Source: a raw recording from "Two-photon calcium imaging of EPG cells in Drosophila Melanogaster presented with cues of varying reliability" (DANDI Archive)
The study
The authors image EPG neurons, the head-direction (compass) cells of the Drosophila central complex, in head-fixed flies walking on an air-supported ball with visual and/or wind cues. They ask how cue reliability shapes the head-direction signal and how cues are combined and learned.

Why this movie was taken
It is one of many recordings, not chosen for what it shows. A bright stripe rotates around an adult female (fly 66, 60D05/GCaMP7f) in open loop, independent of her turns; its speed, direction and position are not in the file. Two-photon imaging shows EPG neurons in the protocerebral bridge, which runs across the frame; each half maps the full circle of directions. GCaMP7f brightens with calcium. Top: fluorescence, mean of 12 planes. Bottom: rise above each pixel's 20th percentile in this clip, more smoothed; leftover brain movement also shows there. 138 frames, 0 to 29.88 s, about 0.22 s apart, two volumes averaged per frame; rigid in-plane motion correction, fixed contrast. Scale not recorded; the view is rotated and may be mirrored. Cumulative heading on the ball (degrees): 0 at 0 s, -41 at 5 s, -130 at 10 s, -171 at 15 s, -233 at 20 s, -284 at 25 s, -283 at 27 s.

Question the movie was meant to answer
How is EPG activity distributed along the bridge, and does it change over time while the stripe rotates and the fly turns?

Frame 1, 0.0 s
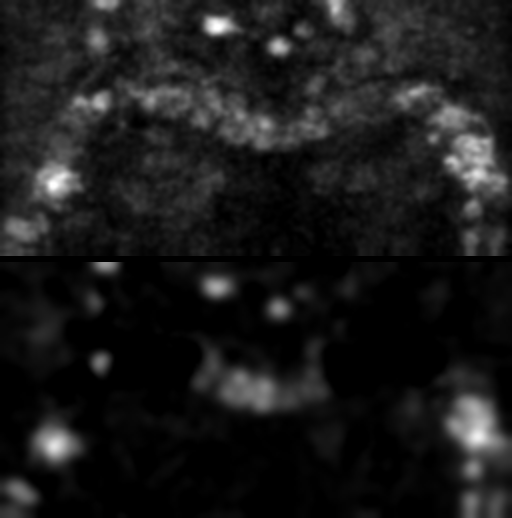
EPG neurons are the fly's compass cells. From work elsewhere, each takes input in one sector of the ring-shaped ellipsoid body and sends an axon to a glomerulus of the protocerebral bridge. Local excitation and broad inhibition hold activity to a single bump on the ring, which the bridge repeats once in each half. Turning signals, carried largely by PEN neurons, push the bump around, while visual ring neurons anchor it to landmarks through plastic inhibitory synapses. Here the stripe rotates independently of the fly's turns, so the two inputs can disagree, and the question is how EPG activity moves under that conflict.

At the start, GCaMP7f reports raised calcium at both lateral ends of the bridge and, more weakly, around the midline, while the middle of each half stays near its own baseline. This need not mean three headings: because each half maps a full circle, its lateral and medial ends represent neighbouring directions, so the pattern fits one bump straddling the wrap-around point. The heading itself cannot be read from one frame. The compact bright spots outside the bridge are probably EPG cell bodies; some signal near the lateral ends may also come from somata or neurites rather than glomeruli.

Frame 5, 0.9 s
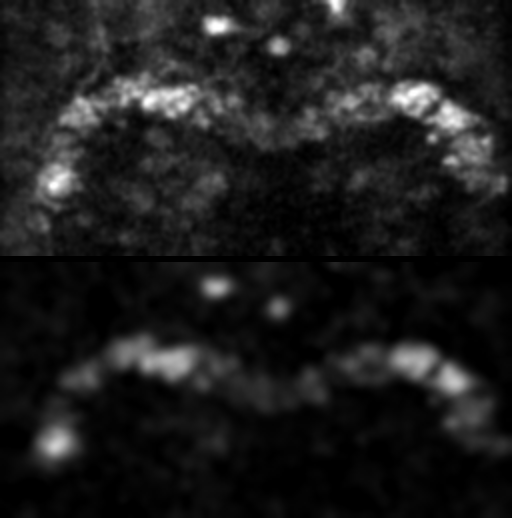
The compact EPG bump gives way to broad activity on two sides of the circle, so the compass briefly holds no single clear direction. From about 0.4 s GCaMP7f signal fades at one lateral end and around the midline, while glomeruli in the middle of both halves brighten together. At 0.7 s much of the bridge is active with little contrast, and by 0.9 s the mid-half peak is barely stronger than what remains at the other lateral end. Matching changes in both halves argue for one compass signal rather than local brain movement.

The new peak lies about three glomeruli, roughly 130°, from the old one, and activity rises modestly on both flanks, so the order does not settle whether the bump slid, or which way, or jumped. A fast sweep would look like this after averaging two volumes and slow decay (half-decay about 0.28 s for GCaMP7f in other fly neurons, PMC10060165). So would a new visual drive building one bump while inhibition suppresses the other. The fly's heading changes by only 4° over the first second, so turning is an unlikely cause unless opposing turns cancelled out. The stripe could be the cause, but its position is unknown.

The compact bright spot at one lateral end fades together with the glomeruli beside the midline in the other half, which represent nearly the same heading, so it probably carries EPG bump activity. Several spots outside the bridge vanish within 0.2 s and probably reflect brain movement.

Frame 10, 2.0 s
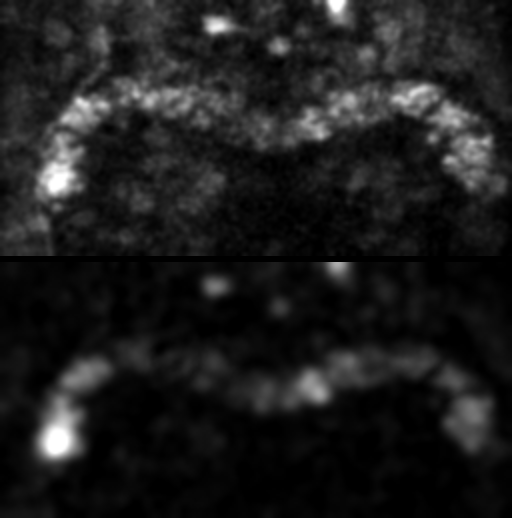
The EPG network settles the split in favour of the wrap-around region. Mid-half activity peaks at about 1.1 s, and both sites are active until about 1.5 s. Then GCaMP7f signal fades in mid-half glomeruli while calcium rises strongly at one lateral end and, in the other half, beside the midline. The opposite lateral end brightens only slightly, so by 2.0 s the bump is centred about one glomerulus away from where it started. Matching changes in both halves argue for one compass signal rather than local brain movement.

The handover takes about 0.9 s. Activity near the wrap-around never disappeared, and the glomeruli between the two sites brighten only modestly, so I cannot tell whether the bump came back the way it left, carried on around the circle or re-formed. A visual drive at a new position could be building a bump while inhibition suppresses the old one, but slow calcium decay could make a fast slide look similar.

The fly turns 84° between 1 and 2 s, its largest turn so far, so PEN-driven turning signals could contribute here as well as the stripe. The compact lateral spot brightens in step with the midline glomeruli of the other half, as an EPG glomerulus should.

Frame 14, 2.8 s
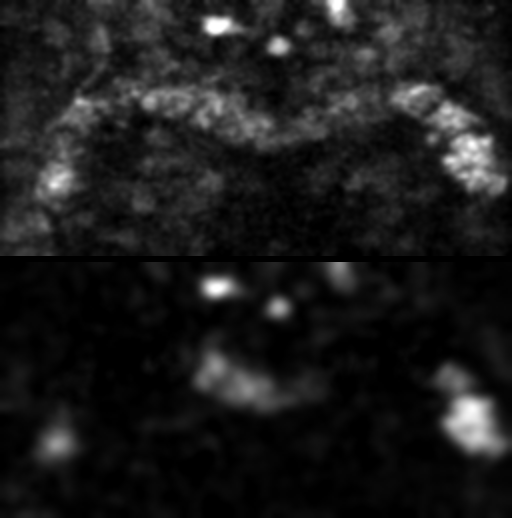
The compass bump has crossed the wrap-around point of the bridge. In one half, GCaMP7f signal beside the midline fades while the lateral end brightens; in the other, the lateral end fades while activity builds beside the midline. These opposite-looking changes are one circular shift in the same direction in both halves, roughly one to two glomeruli. At 2.0 s weak activity still trailed on the side the bump is leaving, and the glomeruli nearest the new position brighten next, so this looks like a slide.

Most of the handover occurs by 2.4 s; the bump then creeps onward. The glomeruli left behind dim, consistent with EPG-recruited inhibition, although calcium decay limits the timing. The fly turns only 12° between 2 and 3 s, after the 84° turn of the second before, so self-motion alone is an unlikely cause unless the compass lags the turn; stripe position is unknown.

Two compact spots outside the bridge brighten steadily in place while a third does not. They are probably EPG cell bodies with different preferred headings.

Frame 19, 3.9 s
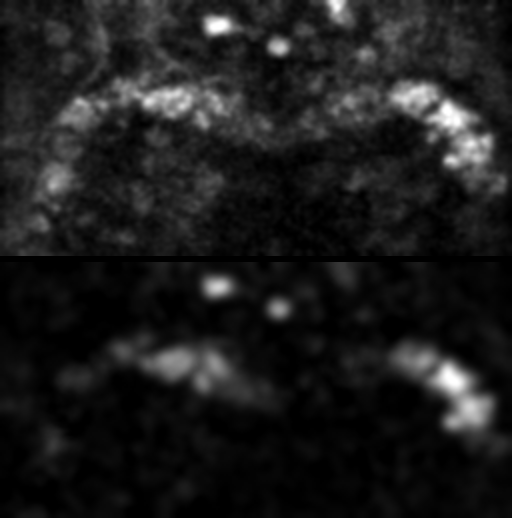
The compass bump holds its position for about 0.6 s, then slides on in the direction it took across the wrap-around point. GCaMP7f signal barely changes until 3.5 s. By 3.9 s, the peak in one half has moved from the lateral end to the next glomerulus inward, with calcium rising in the one beyond it; in the other half, activity leaves the midline and spreads toward the middle. The remaining signal at that half's lateral end also fades.

Because glomeruli ahead brighten before those behind fully dim, this looks like a slide of active EPGs around the ring, not a jump. It covers one to one and a half glomeruli (roughly 45-65°) in 0.4 s, while the fly's net turn between 3 and 4 s is only 12°. Self-motion alone is therefore an unlikely cause unless opposing turns cancelled out, and pull from the stripe through ring neurons fits better, although stripe position is unknown.

The two brightest putative somata dim only slightly, perhaps reflecting slower somatic calcium.

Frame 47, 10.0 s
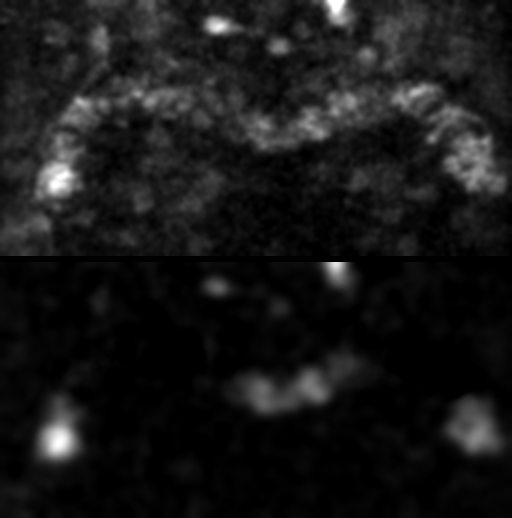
The compass bump completes its advance, comes back, then sweeps most of the way around the circle. By 5.0 s EPG activity is concentrated in the middle of both halves, with the midline and lateral ends quiet. It then slides back about 130°, glomerulus by glomerulus, and by 6.1 s the peak in one half is again at the lateral end, with matching activity near the midline in the other. It stays there until about 7.0 s. After a small advance and retreat, the bump takes off between 8.1 and 8.5 s. GCaMP7f signal passes through the middle of both halves at 8.7-9.2 s, close to 4 s after the previous mid-half visit, and reaches the wrap-around region by 10.0 s.

Intermediate glomeruli light up in order after 8.5 s, so this is probably a fast slide, although at 8.3-8.5 s activity spans much of the bridge and one lateral end brightens early together with the other half's midline. The sweep covers roughly 270° in about 2 s, while the fly turns only 16° net between 8 and 10 s. Stripe-driven ring-neuron input probably contributes, but its position is unknown. The 47° turn between 5 and 6 s could have helped the retreat.

Two putative somata dim as the bump leaves and a third brightens as it arrives elsewhere, strengthening their identification as EPG cell bodies with different preferred headings.

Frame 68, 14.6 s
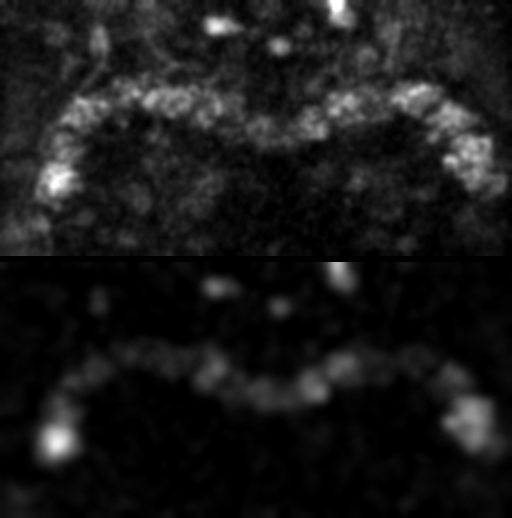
The compass bump lingers at the wrap-around point, visits the opposite part of the circle, then returns and loses contrast. Until 11.6 s, EPG activity only wobbles between the lateral ends and midline. At 11.8-12.0 s contrast drops and old and new sites are active together; by 12.2 s GCaMP7f signal peaks in the middle of both halves while the midline falls silent, a shift of roughly 170° in 0.6 s. The bump then drifts onward about one more glomerulus by 13.1 s, again close to 4 s after the previous mid-half visit. From 13.1 to 14.0 s it goes back to the wrap-around, with the glomeruli between peaking in turn. The outward move could be a slide or a jump; the return looks like a slide.

The fly turns 33° one way between 11 and 12 s and 64° the other way over the next 2 s, so turning could contribute, but the bump's excursions are several times larger and visual input probably drives much of them. From 14.0 to 14.6 s heading is unchanged, yet calcium becomes weak and spreads over nearly the whole bridge, with the ends still strongest. This could be a bump moving quickly and blurred by calcium decay, or weakened competition under conflicting drives.

A putative soma dims during the mid-half visit and recovers at 14.0 s, again matching a cell tuned near the wrap-around.

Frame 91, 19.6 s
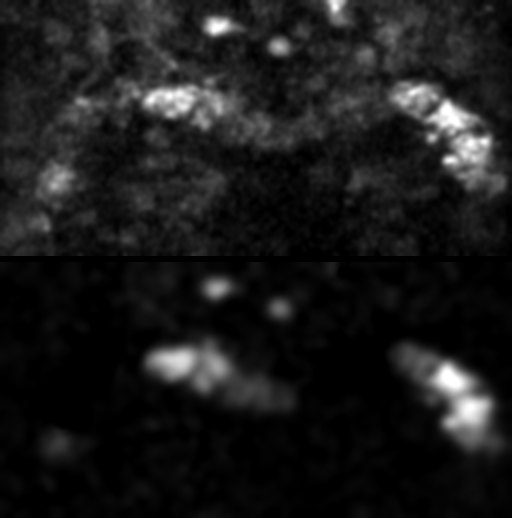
The compass network pulls itself back into a single sharp bump after its low-contrast state. GCaMP7f signal stays weak and spread along both halves until about 15.7 s; by 16.1 s calcium is concentrated in mid-half glomeruli while the lateral ends and midline fall quiet. The diffuse phase thus lasts about 1 s, several times the GCaMP7f half-decay measured in other fly neurons (about 0.28 s, PMC10060165), so decay of one old bump does not explain it alone; weakened competition or a bump in transit still fits. The fly's heading reads the same at 14, 15 and 16 s, so turning is an unlikely trigger. Recovery of contrast is what renewed local excitation and broad inhibition would produce.

The bump holds until 17.0 s. By 17.7 s it has shifted about three glomeruli (roughly 135°), toward the midline in one half and the lateral end in the other, the same circular direction. It backs up by one to one and a half glomeruli by 19.0 s, then moves partly forward again by 19.4 s. The fly turns only 29° between 17 and 18 s, so stripe input may drive most of the large shift; the later wobble coincides with a small turn the other way.

Two putative somata dim during the mid-half phase and rebrighten by 17.9 s, while a third fades, consistent with different heading tuning.

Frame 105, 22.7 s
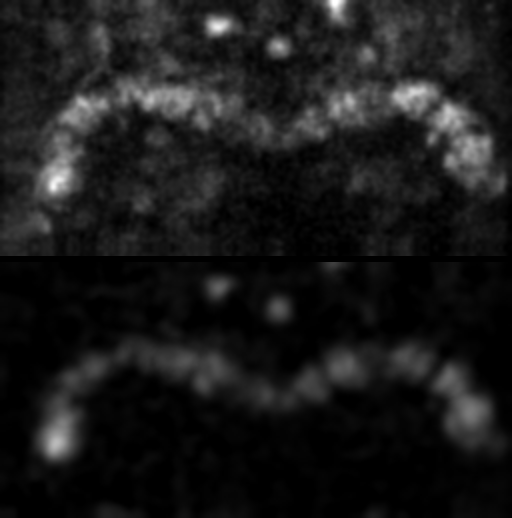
The compass bump backs up, reverses, slides across the wrap-around point and then loses its shape. Between 19.6 and 20.5 s, EPG activity shifts about two glomeruli (roughly 110°) into the middle of both halves, toward the midline in one half and laterally in the other. By 21.2 s it is returning, and by 22.2 s it occupies one lateral end and the midline region, with the opposite lateral end newly active. Overlapping activity in neighbouring glomeruli favours a slide, covering roughly 150° in 1.5 s, although contrast dips briefly near 21.8 s. The mid-half visit again comes close to 4 s after the last.

The fly turns 86° between 19 and 21 s and 23° back in the next second, so turning could contribute, but the bump's return starts before 21 s and is far larger than that 23°; stripe input may supply the rest.

At 22.7 s weak calcium spans both halves. Mid-half glomeruli that were near baseline at 22.2 s have gained signal, so slow GCaMP7f decay of older activity cannot explain it. Either the bump swept the circle within about half a second, or competition weakened and many EPGs fired together.

Two putative somata dim at 20.7 s and recover by 22.2 s, again matching wrap-around tuning.

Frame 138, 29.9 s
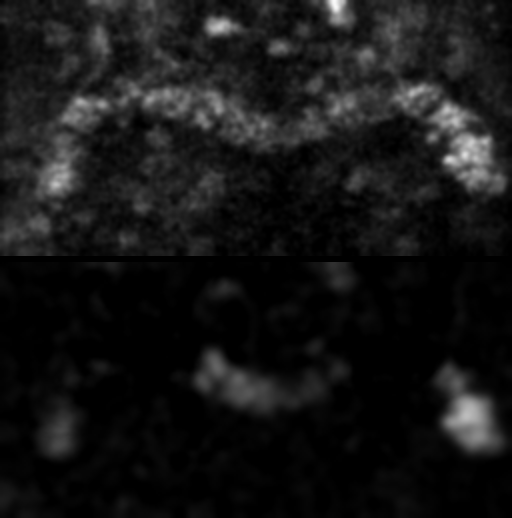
The compass network restores a compact bump by 23.6 s, and EPG activity in the middle of both halves reaches its highest level at about 24.2-24.6 s. Weak, broad calcium persists until about 23.1 s, then mid-half glomeruli brighten in both halves together while the midline and one lateral end fall quiet, as renewed EPG competition would produce.

The bump then slides about 60° by 26.0 s, rests until 27.0 s and slides back by 27.9 s. The fly's heading changes by only 3° between 24 and 27 s, so the first slide happens without net turning and points to visual input. The return to mid-half comes about 3.7 s after the 24.2 s peak, so the rhythm of earlier visits continues with a smaller excursion.

Meanwhile the bump fades, its peak falling by about a third between 24.5 and 28 s. In other flies EPG bump amplitude varies with turning speed (PMC5440168), so standing still may contribute; some bleaching is possible. From 28.8 s the mid-half signal weakens further before the opposite lateral end brightens at 29.0-29.7 s. By 29.9 s that end is strongest, with weaker activity around the midline, a backward shift of roughly 150° in about 1 s. Fading before the new peak appears suggests a weakened bump re-forming, but a blurred fast slide remains possible. No heading is available after 27 s to separate stripe from turning.

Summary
EPG neurons hold the fly's sense of heading as one activity bump, which the bridge repeats in each half. From other work, mutual excitation and broad inhibition keep the bump single, PEN input moves it as the fly turns, and visual ring neurons pull it toward landmarks. In this fly the bump rarely settles, and it moves with a rhythm. It starts at the wrap-around point, splits into two weak sites at 0.7-1.5 s, re-forms near the wrap-around by 2.0 s and crosses it by 2.8 s. It then alternates between the wrap-around region and the middle of each half: mid-half activity peaks at 1.1, 5.0, 8.9, 12.9, 16.6, 20.5, 24.2 and 27.9 s, every 3.7-3.9 s. The sweep from 8.1 to 10.0 s covers most of the circle. Activity is flat at about 14.8-15.7 s and 22.7-23.1 s, and each time a compact mid-half bump follows. That bump is strongest at 24.2-24.6 s, makes a smaller excursion while the fly hardly turns, fades, and returns toward the wrap-around by 29.9 s.

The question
EPG activity is usually concentrated in one circular bump, seen once per half: in mid-half to medial glomeruli of one half and lateral glomeruli of the other at 19.6 s, or at both lateral ends and the midline at 10.0 s. It changes strongly over time, by slides, reversals and brief losses of shape (0.7-1.5, 8.5, 12.0, 14.8-15.7 and 22.7 s). The fly turns mostly one way, about 284° over 25 s, whereas the bump repeatedly reverses, and its movement per second is uncorrelated with the turn in that second. So it does not simply copy heading. By contrast, in a closed-loop recording of another fly the bump moved about 230° while the fly turned about 290°. The movie answers the distribution and the change clearly. It answers the cause only partly, because stripe position is missing and heading is sampled once a second.

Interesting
Stripe rhythm: Eight mid-half visits recur every 3.7-3.9 s, and the timing holds even while heading is steady at 24-27 s. Another fly under a rotating stripe showed a 3.9 s rhythm. A third, which hardly turned for 25 s, cycled every 1.9 s; a second recording of this fly and one of a fourth fly had weaker 1.9 s components. This fits stripe rotations near 94 and 188°/s capturing the compass. Confidence in the rhythm is high, in the stripe as its cause moderate. Yet some legs run back and forth (4-6, 12-14 and 20-22 s) instead of circling steadily, perhaps because turning signals or a partly hidden stripe oppose the pull. Compare decoded bump phase with stripe logs, then vary stripe speed.

Diffuse states: Bridge activity flattens without an overall fall in calcium, often as the bump crosses to the opposite side. The longest state, about 1 s, occurs while heading reads unchanged from 14 to 16 s. Competition may weaken when cues conflict, or a fast bump may be blurred by calcium decay. Confidence that contrast falls is high, in weakened competition low. Image faster, or record voltage, and compare with closed-loop trials.

Fading bump: Peak EPG activity drops by about a third from 24.5 to 28 s, after the fly has stopped turning. In other flies EPG bump amplitude varies with turning speed (PMC5440168), but the strongest activity here also comes when the fly is hardly turning, and bleaching could contribute. Confidence in the fade is moderate to high, in its cause low. Fit bump amplitude separately from phase, then regress it on turning speed and stripe-bump mismatch.

